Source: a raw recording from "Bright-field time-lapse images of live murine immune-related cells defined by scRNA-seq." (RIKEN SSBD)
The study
The depositors filmed single live mouse cells, then isolated each with an automated cell picker and profiled it by single-cell RNA sequencing, which gave its type. One set covers three cell lines (T cell, leukemia, hematopoietic progenitor); another covers primary blood CD4+ T, CD8+ T and B cells.

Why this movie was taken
It is one of many recordings pairing a cell's appearance over time with its sequencing-defined type; it was not chosen for a particular event. This cell was typed as the leukemia line; the lines were apparently imaged as a mixture (inferred from the file name). Greyscale bright field, one focal plane, 20x objective, no fluorescent marker; brightness is optical contrast and depends on focus. 30 frames, 1 min apart, 0 to 29 min. The field is a 32 x 32 µm crop, enlarged 4x to 0.08 µm per pixel, with fixed contrast. The crop seems re-centred in each frame, so travel cannot be measured and surroundings may shift; material can be cut off at the edges. Any other cell in view is of unknown type. No treatment or control is recorded; medium, temperature and substrate are unknown.

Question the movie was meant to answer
What do the shape, outline and internal texture of a cell of this type look like over half an hour, and do they change?

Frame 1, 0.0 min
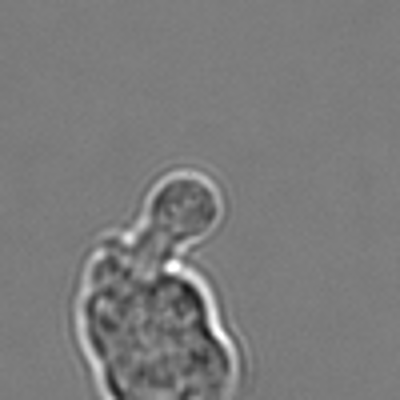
The system is a single live mouse leukemia-line cell, a blood-lineage cell that usually grows with little or no attachment. In such cells, an actomyosin cortex beneath the plasma membrane sets the shape. Even cortical tension and internal pressure favour a sphere, while local actin polymerisation, contraction or detachment of membrane from cortex pushes out lamellae, blebs or lobes. A large nucleus, mitochondria and vesicles give unstained cytoplasm its mottled refractive texture. The recording asks whether this shape and texture hold or remodel over half an hour, to be paired with the cell's transcriptome.

At the start the cell is strongly polarised, or caught in contact with a neighbour. A body about 12 µm wide, cut off by the crop, narrows to a neck roughly 3 µm across that opens into a round knob of about 5-6 µm. The outline runs on through the neck, suggesting one cell with shared cytoplasm. The knob is granular, so it probably already contains organelles, unlike a newly inflated, clear bleb. It could be a mature bleb, a uropod-like tail or a leading lobe; a small attached cell is not excluded. The sharp, unbroken margin suggests intact membrane, with no sign of lysis. Whether the knob is growing, retracting or pinching off needs later frames.

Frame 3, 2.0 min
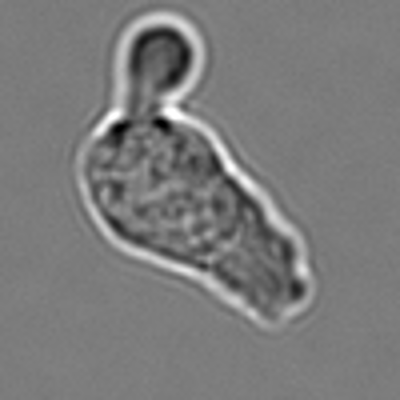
The leukemia cell is actively remodelling along a front-rear axis, and its whole length, about 26 µm, is now in view. The neck and knob persist but swing: by 1 min the cell is bent into a C, and by 2 min it has straightened. A knob that stays on its neck this long, while an organelle-poor extension forms the opposite end, fits a uropod better than a short-lived bleb, since blebs in other cells usually retract within a minute or two. In migrating leukocytes, myosin contraction narrows the rear while actin polymerisation drives the front. That probably applies here, but the re-centred crop hides travel, so front and rear remain inferred.

The presumed front changes from a broad, faint, probably thin lobe at 1 min to a narrower, sharply bounded taper with fine lengthwise streaks, perhaps folds or cytoskeletal bundles. The knob's granules fade as its rim thickens, which may only reflect it tilting out of focus. An attached small cell is still possible.

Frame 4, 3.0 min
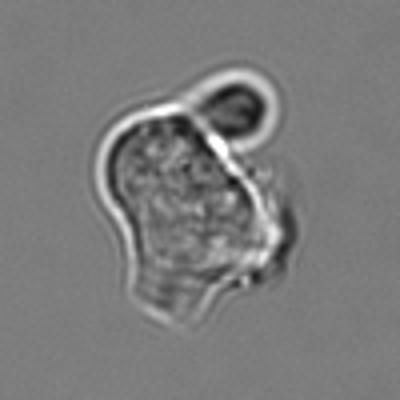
The leukemia cell is migrating body-first with the knob in tow. Against the faint fixed background it has moved roughly 15-20 µm since 2 min, toward the end opposite the knob, so that end is probably the true front and the knob the rear. Travel this fast, about 10 µm or more a minute, is typical of amoeboid leukocytes.

The knob now lies against the body's flank and the open neck has disappeared from view, so the neck has probably shortened or folded over, bringing overall length down to about 21 µm. The knob stays near 6 µm wide, which argues against its contents draining into the body. A sharp boundary separates the two along most of their contact, so this frame cannot show whether cytoplasm is shared: a folded uropod fits best, an attached small cell less well.

At the leading end, the taper has given way to a short, organelle-poor extension and, beside it, a thin, irregular, dark-edged fringe, probably an actin-driven ruffle partly out of focus. The granular body remains sharply bounded, with no sign of lysis.

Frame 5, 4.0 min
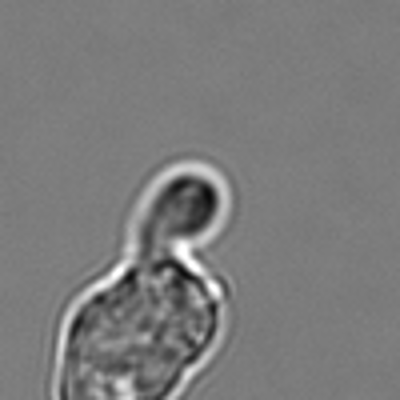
The leukemia cell has pulled its body away from a lagging tail, reopening the neck. Relative to the fixed background the knob moved only about 3-4 µm, while the body's rear advanced several micrometres further in the same direction. The neck, about 3 µm wide, was therefore drawn out by the advancing body rather than swung free by the knob. Grey cytoplasm runs through the neck into the granular body, and the sharp boundary that separated them a minute ago no longer crosses it; it was probably the body's edge seen beside a folded neck, which weakens the attached-cell reading. The knob keeps roughly its earlier size, so the neck is neither visibly pinching it off nor draining it. A persistent tail that follows the body fits a uropod, in which contractile actomyosin probably holds the constriction.

The body's visible margin is smoother, and the irregular fringe has largely gone, leaving only a bump about 1 µm across on one flank. The fringe has probably retracted or folded back, though tilting out of focus remains possible. The presumed front lies outside the crop.

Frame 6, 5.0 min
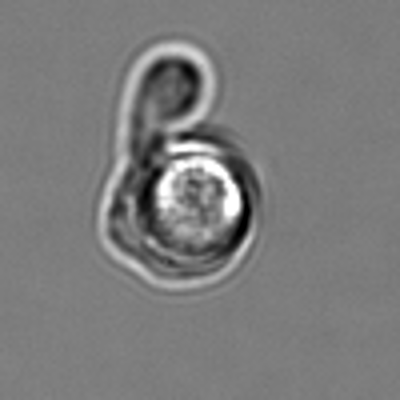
The leukemia cell's visible body has drawn into, or tipped up as, a compact mass while its travel stays slow; the knob has moved only about 4 µm in the last minute. The mottled, tapering profile is replaced by a strongly refractive, granular dome about 9 µm across, set within a darker rim of cytoplasm with curved ridges. A plausible cause is actomyosin contraction combined with the front retracting or swinging upward, which would thicken the body along the optical axis so that it acts as a lens. The ridges may then be membrane folded during that shape change. A second round cell lying over this one is less likely than the dome's sharp edge suggests, because solitary cells of the same line in this set briefly show similar bright, dark-rimmed regions.

The knob keeps its size, and its roughly 3 µm neck still joins the peripheral cytoplasm along a continuous outline, further supporting a persistent tail. Whole length is about 20 µm, shorter than the 26 µm at 2 min, with no long front extension visible. The intact margin gives no sign of lysis.

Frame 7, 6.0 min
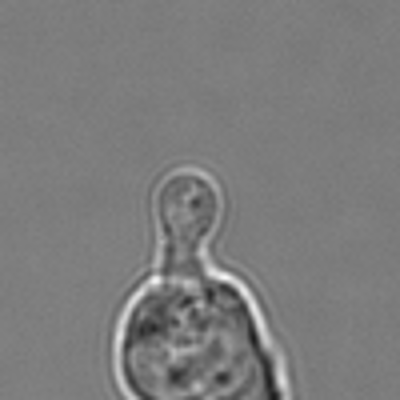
The leukemia cell surges forward as it undoes the compact form of a minute ago. Relative to the fixed background, body and knob have both advanced about 12-13 µm, body leading, so the compact stage preceded a burst of travel rather than a lasting stop. The strongly refractive dome is gone, and the body is again a broad, mottled mass about 13 µm wide with scattered granules, running out of the crop at the leading end. Reversal this fast suggests that much of the 5 min dome was body raised or contracted along the optical axis, acting as a lens; a second cell lying on top is unlikely.

The knob and its 3 µm neck persist, now straight and in line with both the body and the direction of travel, as a uropod would be. Distinct granules reappear in the knob, so their earlier fading was probably defocus, not organelles leaving; in a migrating B-cell leukemia line, vesicles gather in the uropod (PMC9763939). A bright line crosses the neck's base, probably the body's shoulder overlapping it, though a membrane boundary is not excluded.

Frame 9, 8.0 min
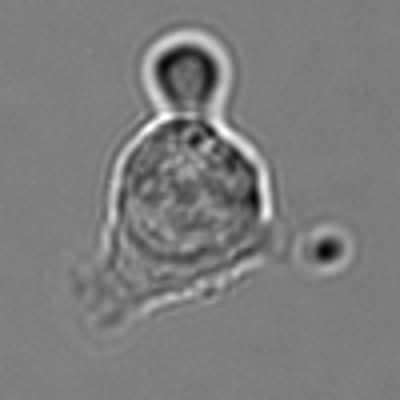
The leukemia cell keeps travelling body-first, about 9 µm to 7 min and 6 µm to 8 min against the fixed background, while its front is remodelled and the constricted rear persists. At 7 min the body is nearly round, with a crescent and a small blurred protrusion at its margin. By 8 min a pale, organelle-poor skirt extends several micrometres beyond the granular mass at the leading end, finishing in an oblique beaded edge about 8-10 µm long and a faint, ragged corner. Actin polymerisation spreading and ruffling a thin lamella would explain this, and its place at the leading end supports it, though tilting could expose an existing one.

A rounded, granular region about 10-11 µm across lies inside the outline at both times. It is probably the large nucleus with organelles crowded around it, and may account for much of the 5 min dome.

The knob keeps its size, but its neck looks shorter and its granules vanish behind a thick rim, consistent with the tail tilting out of focus. The 2 µm sphere nearby could be debris, a shed vesicle or a raised process tip.

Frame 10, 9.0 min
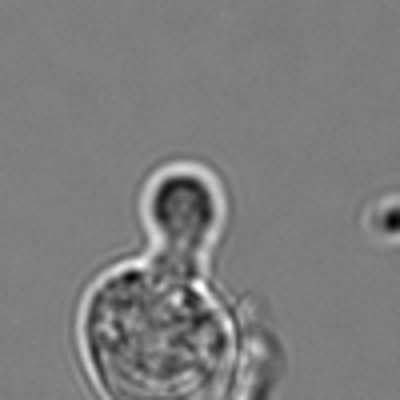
The leukemia cell has moved about 14-16 µm in the last minute, body first and knob trailing, toward the side where the skirt's ragged corner lay at 8 min. The small sphere shows this directly: it is now roughly 13 µm from the body but has not shifted relative to the fixed background, so it is settled debris that the cell has left, not a process tip.

The neck looks longer again, and mottled, granular cytoplasm runs from the body into its base. The bright line that crossed there a minute ago is gone, as an overlapping shoulder would allow. The knob remains about 5-6 µm wide, so it is neither visibly draining nor being pinched off, and it is carried along as a uropod would be.

On the flank away from the direction of travel, a lobe about 3-4 µm wide stands outside the body's sharp margin, with bright internal streaks and an irregular edge. It is probably a lamella folded sideways or left to collapse as the cell turned, although a neighbouring cell entering the crop is possible. The front is cut off, so the fate of the skirt there is unknown.

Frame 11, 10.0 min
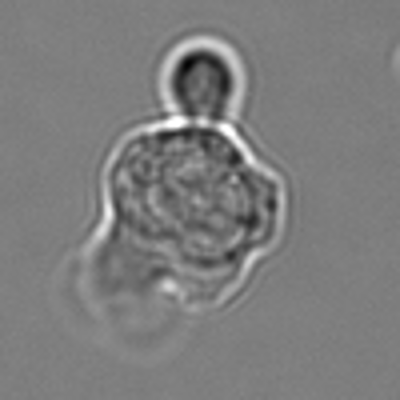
The leukemia cell has almost paused, advancing only about 2-3 µm in the last minute, and shows both ends again, about 26 µm overall, with organelles segregated from its front. Granules and curved contours crowd a rounded mass about 10-11 µm across, which fits a nucleus ringed by organelles. Beyond it, on the leading side, spreads a smooth, nearly granule-free lobe roughly 8 µm wide. Actin networks in leukocyte lamellae typically exclude organelles, so this is probably a lamella, though a large bleb could look alike. Its blurred outer contour suggests that it rises out of the focal plane, and a lamella lifted off the substrate would gain little traction, which may be why the cell slows. The bright spot at its base may be a membrane fold.

The flank lobe seen at 9 min has probably merged into an angular bulge inside the body's outline, which supports a protrusion of this cell rather than a neighbour.

The knob keeps its size, but the neck looks shorter and the bright line again crosses its base. That line comes and goes, probably with tilt, and cannot settle whether the cytoplasm is continuous.

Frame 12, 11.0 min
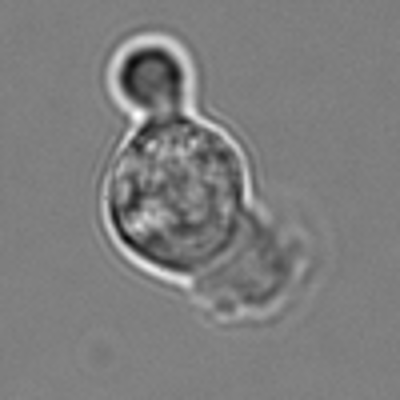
The leukemia cell moves off again, about 16 µm body-first since 10 min, and has replaced the lamella at its front while its rear stays constricted. The smooth lobe seen a minute ago is gone, and a lobe about 7 µm across with a ruffled, beaded edge now leaves the body on the other side of the knob-body axis. Actin polymerisation has probably shifted to a new patch of leading cortex as the old lobe collapsed or was overrun by the advancing body; the cell rolling about its long axis could swing one lamella across, but fits steady travel less well. The scalloped margin favours an actin-rich lamella over a smooth, pressure-inflated bleb.

The body has lost its angular bulge and narrowed from nearly 14 to about 11 µm, probably as cortical tension smoothed it or the bulge fed into the new lobe. Its granular contents end at a curved boundary across the lobe's base, so organelles remain largely excluded.

The knob keeps its size on a neck about 3 µm wide. The bright line at the neck's base has faded again, which does not settle cytoplasmic continuity.

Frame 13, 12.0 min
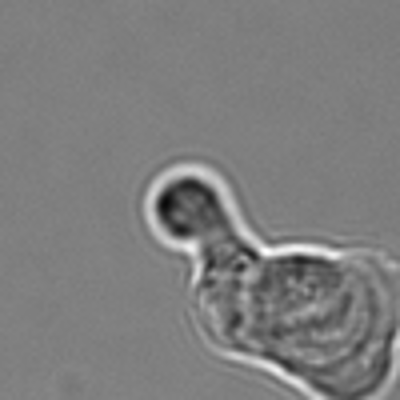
The leukemia cell has turned toward the side where the ruffled lobe lay at 11 min and stretched as it went. Against the fixed background the body advanced about 14 µm and the knob only about 9 µm, so the lobe probably steered the cell as its leading lamella, and the front outran the rear. The visible body, at least 16 µm long and partly cut off, narrows toward the neck, where granular cytoplasm fills a tapered shoulder and reaches into the neck's base. No boundary crosses there, and one flank runs unbroken from knob to body. This favours a tail of the same cell, though an overlapping attached cell is not fully excluded. Actin-driven extension at the front pulling against a slower rear explains the stretch better than the cell rolling to show a longer profile.

The separate ruffled lobe is no longer recognisable. Nested curved ridges now fill the body's broad far half, probably membrane folds of that lamella overlapping or merging with the body, or nuclear contours. A faint, thin edge continues out of view. The knob keeps its size, so the neck shows neither drainage nor pinching.

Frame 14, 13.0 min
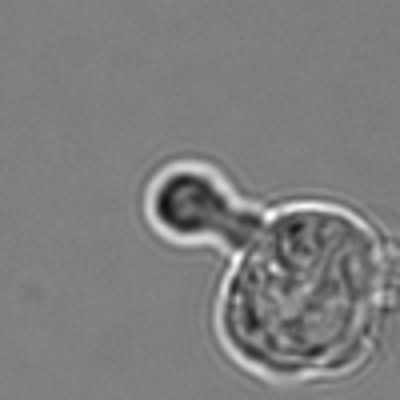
The leukemia cell advances a further 8 µm or so in the same direction, with body and knob keeping pace, and rounds its body as it goes. The tapered, granular shoulder of a minute ago has been replaced by an abrupt junction with the tail. The body is now nearly circular, about 12-13 µm across, with smooth convex flanks. Cortical tension drawing the shoulder cytoplasm into the body would produce this, but so could the cell rolling to show a shorter profile. The neck, still roughly 3 µm wide, now looks free of granules, and a faint contour continues the body's margin across its base, so this frame alone does not show shared cytoplasm.

Curved ridges and coarse granules stand out sharply inside the body, and a second contour runs just within one flank, probably folded membrane or the nuclear boundary brought into focus. On the leading side, away from the knob, an irregular, beaded fringe extends out of view, probably an actin-rich ruffle keeping the front active while the rest rounds. The knob again holds its size.

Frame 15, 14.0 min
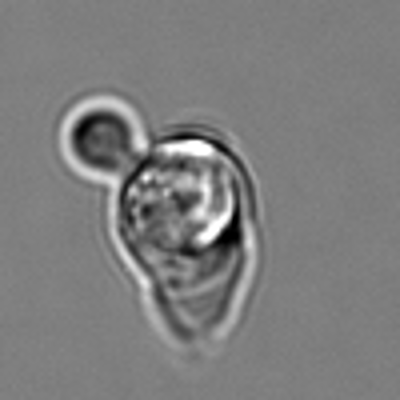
The leukemia cell again separates a compact, organelle-filled mass from a smoother presumed front. Granules are packed into a sharply bounded mass about 9 µm across. Beyond it, a tapered, nearly granule-free extension about 7 µm long replaces the beaded fringe, and it points away from the direction in which the fringe lay. Actin-driven extension of a new front with myosin contraction behind could produce this, but so could the cell rolling or bending to bring an existing lamella into view. The curved ridges across the taper are probably membrane folds, and its faint tip may be thin or out of focus.

The bright crescents edging the mass suggest it is thick and steep-sided, probably the nucleus with crowded organelles, partly raised above the focal plane. It resembles the 5 min dome, now with the taper visibly beside it. An overlying cell is unlikely, since the mass sits within this cell's outline.

The knob keeps its size while its neck looks much shorter, through retraction or tilt; it is neither visibly draining nor detaching. How far the cell moved in this minute cannot be judged.

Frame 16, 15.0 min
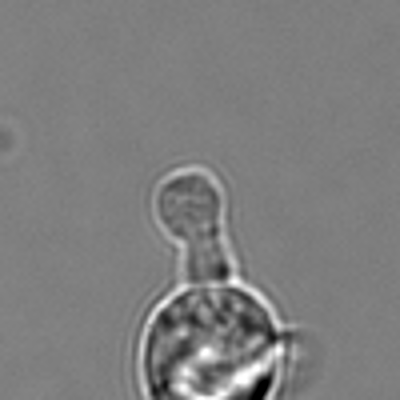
The leukemia cell has moved off in the direction the 14 min taper pointed, confirming that extension as its working front. Against the fixed background the knob advanced about 13 µm and the body further still, so the neck, about 3-4 µm long and 3 µm wide, has probably been drawn out again by a body outrunning its tail. The short neck at 14 min was therefore not lasting retraction.

The knob's thick dark rim has thinned and faint internal texture has returned while its width holds, as expected if it tilted back into the focal plane. One flank runs almost straight from knob to neck, with mottled cytoplasm between them, so the knob and neck probably share contents. The dark spot about 1 µm across at the neck's base could be an organelle or a membrane fold. The body's bright margin still crosses that base, leaving continuity with the body unproven.

The visible body is rounded and about 11 µm wide, with a bright, steep edge crossing its granular interior, probably the organelle-rich mass seen from a new angle. A faint, blurred 2-3 µm projection beside one flank may be an out-of-focus ruffle. The front itself is cut off.

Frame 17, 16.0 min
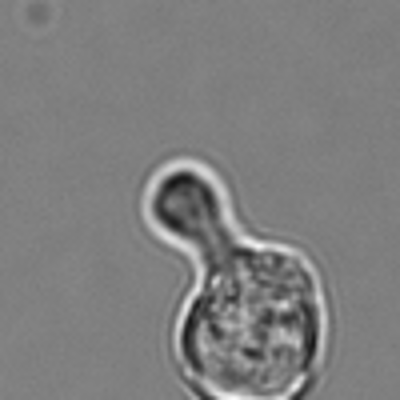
The leukemia cell advances another 9-10 µm with its tail following, and that tail now opens smoothly into one shoulder of the body, giving some of the clearest evidence so far for one cell. The bright margin that closed off the neck's base a minute ago is gone. Lengthwise streaks run from the knob through the neck into granular cytoplasm, and both flanks continue without a notch. The streaks may be cytoskeletal bundles or membrane folds. Because that margin has come and gone before, an overlapping attached cell is still not fully excluded.

The body bulges beside the tail, leaving the tail off-centre. Cortical contraction could have pushed cytoplasm into that shoulder, but the cell rolling would look the same. Fine granules now fill a rounded mass about 11 µm wide, whose leading end is a bright, curved edge. The outline continues past it out of view, so this is probably the organelle-rich region ending, not the cell.

The faint flank projection has disappeared by retraction or tilt. The knob keeps roughly its size; its thicker rim and lost texture fit renewed defocus.

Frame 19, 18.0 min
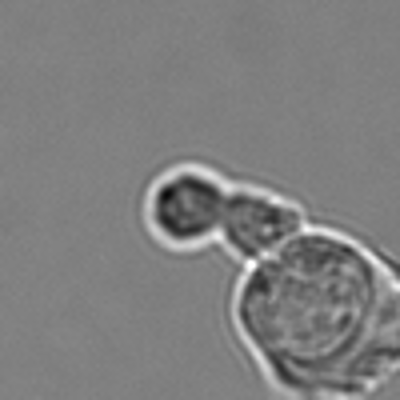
The leukemia cell opens its tail broadly to the body and then shows a granule-filled segment in what had been a neck near 3 µm wide. At 17 min, after a further 9-10 µm of body-first travel, fine granules run from the knob through a slightly wider neck into the body with no partition, strong support for one cell. By 18 min the neck region is a granular segment about 5-6 µm long and up to 5 µm wide, with a waist of roughly 4 µm at the knob and a sharp, notched boundary at the body. The rounded mass moving ahead and overlapping the cell's own tapered shoulder could leave this appearance; cytoplasm squeezed tailward is another possibility. The notched boundary alone does not revive the attached-cell reading, given the continuity a minute earlier.

The knob's granules appear sharply at 17 min and dim again at 18 min as the rim darkens, so focus probably governs their visibility. The lengthwise streaks of 16 min are gone, as transient folds would be.

A round, granular region about 10 µm across, probably the nucleus with surrounding organelles, now sits against the tail. Ridged, probably folded lamella extends beyond it, out of view.

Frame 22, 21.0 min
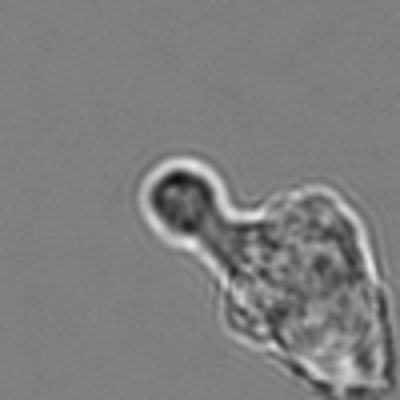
The leukemia cell turns as it migrates, and its swollen neck segment disappears into the body. By 19 min the notched boundary is gone and granular cytoplasm opens broadly from the tail into the body, so that boundary was probably the rounded mass overlapping the cell's own shoulder, which strengthens the one-cell reading. Against the fixed background the cell covers only about 5-6 µm in each of the two minutes to 20 min, while its front bends to one side; it then moves some 13 µm toward that side by 21 min, the knob following. The pivot is therefore mainly a change of heading, with the front reorienting before the cell body and tail follow. At 20 min one flank is smooth and the neck is again near 3 µm wide.

By 21 min the body has swung partway back and tapers to an angular far end, about 26 µm from the knob's tip. The nucleus-like contour, still nested in ridges at 19 min, no longer stands out, and granules scatter across the body; spreading could thin the cell this way, but rolling or defocus could too. A textured lobe about 4 µm across, probably a fold or ruffle, appears on one flank. The knob persists at its usual size.

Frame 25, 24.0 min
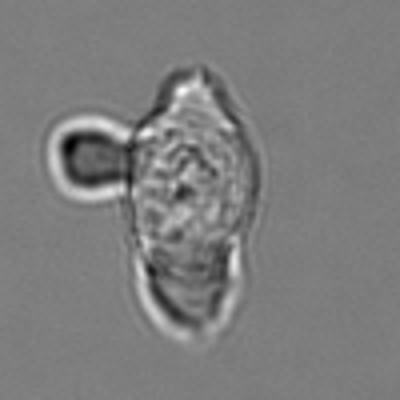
The leukemia cell rounds and bends while still travelling, then stretches across its tail rather than along it. It advances about 12 µm to 22 min and 9 µm to 23 min, knob trailing. By 22 min the tapered body has drawn into a mass about 12 µm wide, probably by cortical contraction, foreshortening or both; its bright far side suggests that part is raised. By 23 min granular cytoplasm joins the tail broadly, and a pale, dark-edged lobe leaves the body to one side of its far end. A minute later the body is a spindle about 21 by 10 µm, with the knob on one flank; travel in that last minute cannot be judged.

Both spindle ends are organelle-poor and ridged, probably actin-rich or folded lamellae around a granular, nucleus-containing middle. They show opposite edge contrast, so they probably lie at different heights, and tilting could exaggerate the reshaping. The cell may be extending two competing fronts while it chooses a heading, or the pale lobe may have swung around. The knob can still be its rear even though it lies beside the body in this frame.

The knob keeps roughly its width, and the body's margin crosses its shortened neck, probably by overlap.

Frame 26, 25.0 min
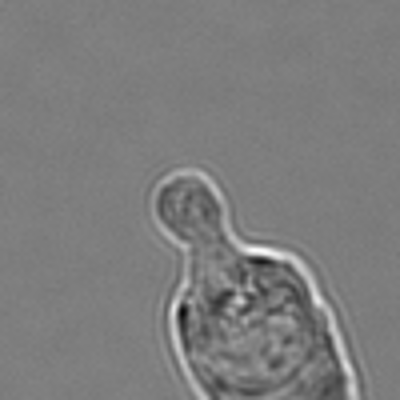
The leukemia cell has settled on one of its two spindle ends as the front and is moving again. Against the fixed background the knob advanced about 13 µm and the body still further, toward the ridged end that shared the knob's edge contrast at 24 min. The opposite, dark-edged end is lost from view, probably retracted or overtaken by the body, so the two extensions behaved as competing fronts and one prevailed; a rolling cell is not fully excluded for the change of outline, but does not explain the travel. The tail has swung back behind the body, nearly in line with it, as a trailing uropod would.

Finely mottled cytoplasm runs from the knob through a neck about 3.5 µm wide into the body. The margin that crossed there at 24 min is gone, so it was probably overlap, again favouring one cell. Two rounded shoulders flank the neck.

A granular region about 10 µm across, probably the nucleus with surrounding organelles, lies just behind the neck, ending in a curved boundary. The body continues past it out of view, so the present front cannot be judged. The knob keeps its width, and its granules reappear as its rim thins, fitting renewed focus.

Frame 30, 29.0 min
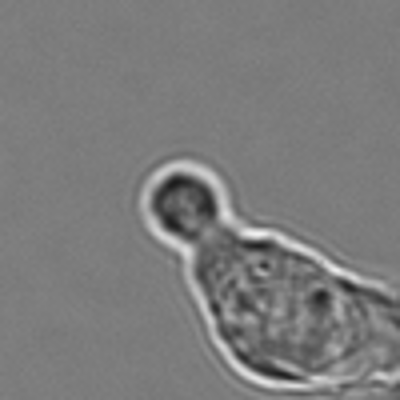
The leukemia cell migrates to the end with its tail trailing, covering about 8-12 µm each minute since 25 min. At 26 min the body is a smooth pear, with granular cytoplasm running into the neck. By 27 min a thin, ridged fringe flanks a rounded, organelle-packed mass, probably a ruffling actin-rich lamella that begins a turn. A minute later the body's long axis lies crosswise to the tail, and by 29 min the cell has moved along that new axis, so the crosswise layout is a change of heading in which the front turns before the rear. The smooth lobe about 4-5 µm across at 28 min sits at the rear, near the tail, and is gone by 29 min; it was probably a bleb or a remnant of old margin that retracted as the cell left.

The knob's contrast inverts at 28 min and returns at 29 min while the body's edge stays bright, so the tail probably lifts or dips, and some apparent reshaping is tilt.

The cell ends tapered, its granular mass leading into a narrower, ridged extension that runs out of view. Over the half hour, body outline and texture changed minute by minute, while the 5-6 µm knob followed without draining or detaching, as a uropod would. An attached cell is unlikely. No lysis is visible.

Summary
The leukemia cell is a fast, body-first migrator with a restless front and a persistent trailing tail. The crop is centred on the knob in most frames and on the body in others, so position in view means little, but the faint fixed background, with settled specks that move with it, gives travel for 24 of 29 intervals. The knob moves about 10 µm per minute (median), always within about 50° of the direction toward the body, and about 100 µm net between 2 and 13 min; travel nearly pauses at 10 min. A granular body about 12 µm wide joins a 5-6 µm knob through a neck of about 3 µm. The body elongates (2, 12, 21, 29 min), rounds (7, 13, 22 min) and twice lies crosswise to the tail (24, 28 min), each time before moving off along its new axis. Smooth or ridged, organelle-poor extensions come and go at the leading end (8, 10, 11, 14, 27 min), probably actin-rich lamellae. Granules crowd a rounded mass of about 10 µm, probably around the nucleus. The neck folds at 3 min and is drawn out when the body outruns the tail (4, 15 min), but the knob neither drains nor detaches. Granular cytoplasm running through the neck (17, 25, 26 min) favours one cell.

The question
The movie answers much of it. This cell is not a simple sphere: it has a constricted tail, a sharply bounded, mottled body and a smoother or ridged front. Its outline changes within minutes, as 0, 6, 12, 16 and 29 min show, while the knob-and-neck plan lasts throughout. Internal texture also changes, but tilt and focus explain part of this, because the knob's granules fade and return at nearly constant width. The front is often cut off, so total shape and area cannot be followed. Of three other leukemia-line cells viewed from the set, all polarise and two keep a similar narrow tail for half an hour, whereas one T-line and one progenitor-line cell stay compact without one; this suggests, but with so few cells cannot establish, a trait of the line. No division or lysis is visible.

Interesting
1. The knob keeps its width for 29 min and trails the moving body, as a uropod does; a migrating B-cell leukemia line also shows pronounced, vesicle-rich uropods (PMC9763939). Confidence is fairly high for a trailing tail of this cell, moderate for its molecular identity as a uropod and low for a contractile collar at the neck. Uropod-marker and myosin imaging with myosin inhibition, and photobleaching of a cytoplasmic dye across the neck, would test this.

2. Organelles repeatedly stay out of the leading lobes (8, 10, 14 min), suggesting actin-rich lamellae; large blebs or folded membrane could look alike. At 11 and 14 min the lobe points where the cell next goes. Confidence is moderate. An F-actin reporter with fast three-dimensional imaging and Arp2/3 inhibition would help.

3. The apparent swings of body and tail are largely turns: the front takes a new direction (11, 19-20, 24, 28 min) and the knob then follows. Confidence is moderate to high for travel and turning, low for what sets the heading. Flow is an unlikely cause, since nearby specks stay put and travel follows the cell's own axis, but uncropped tracking, adhesion-sensitive imaging and a killed-cell control would settle it.

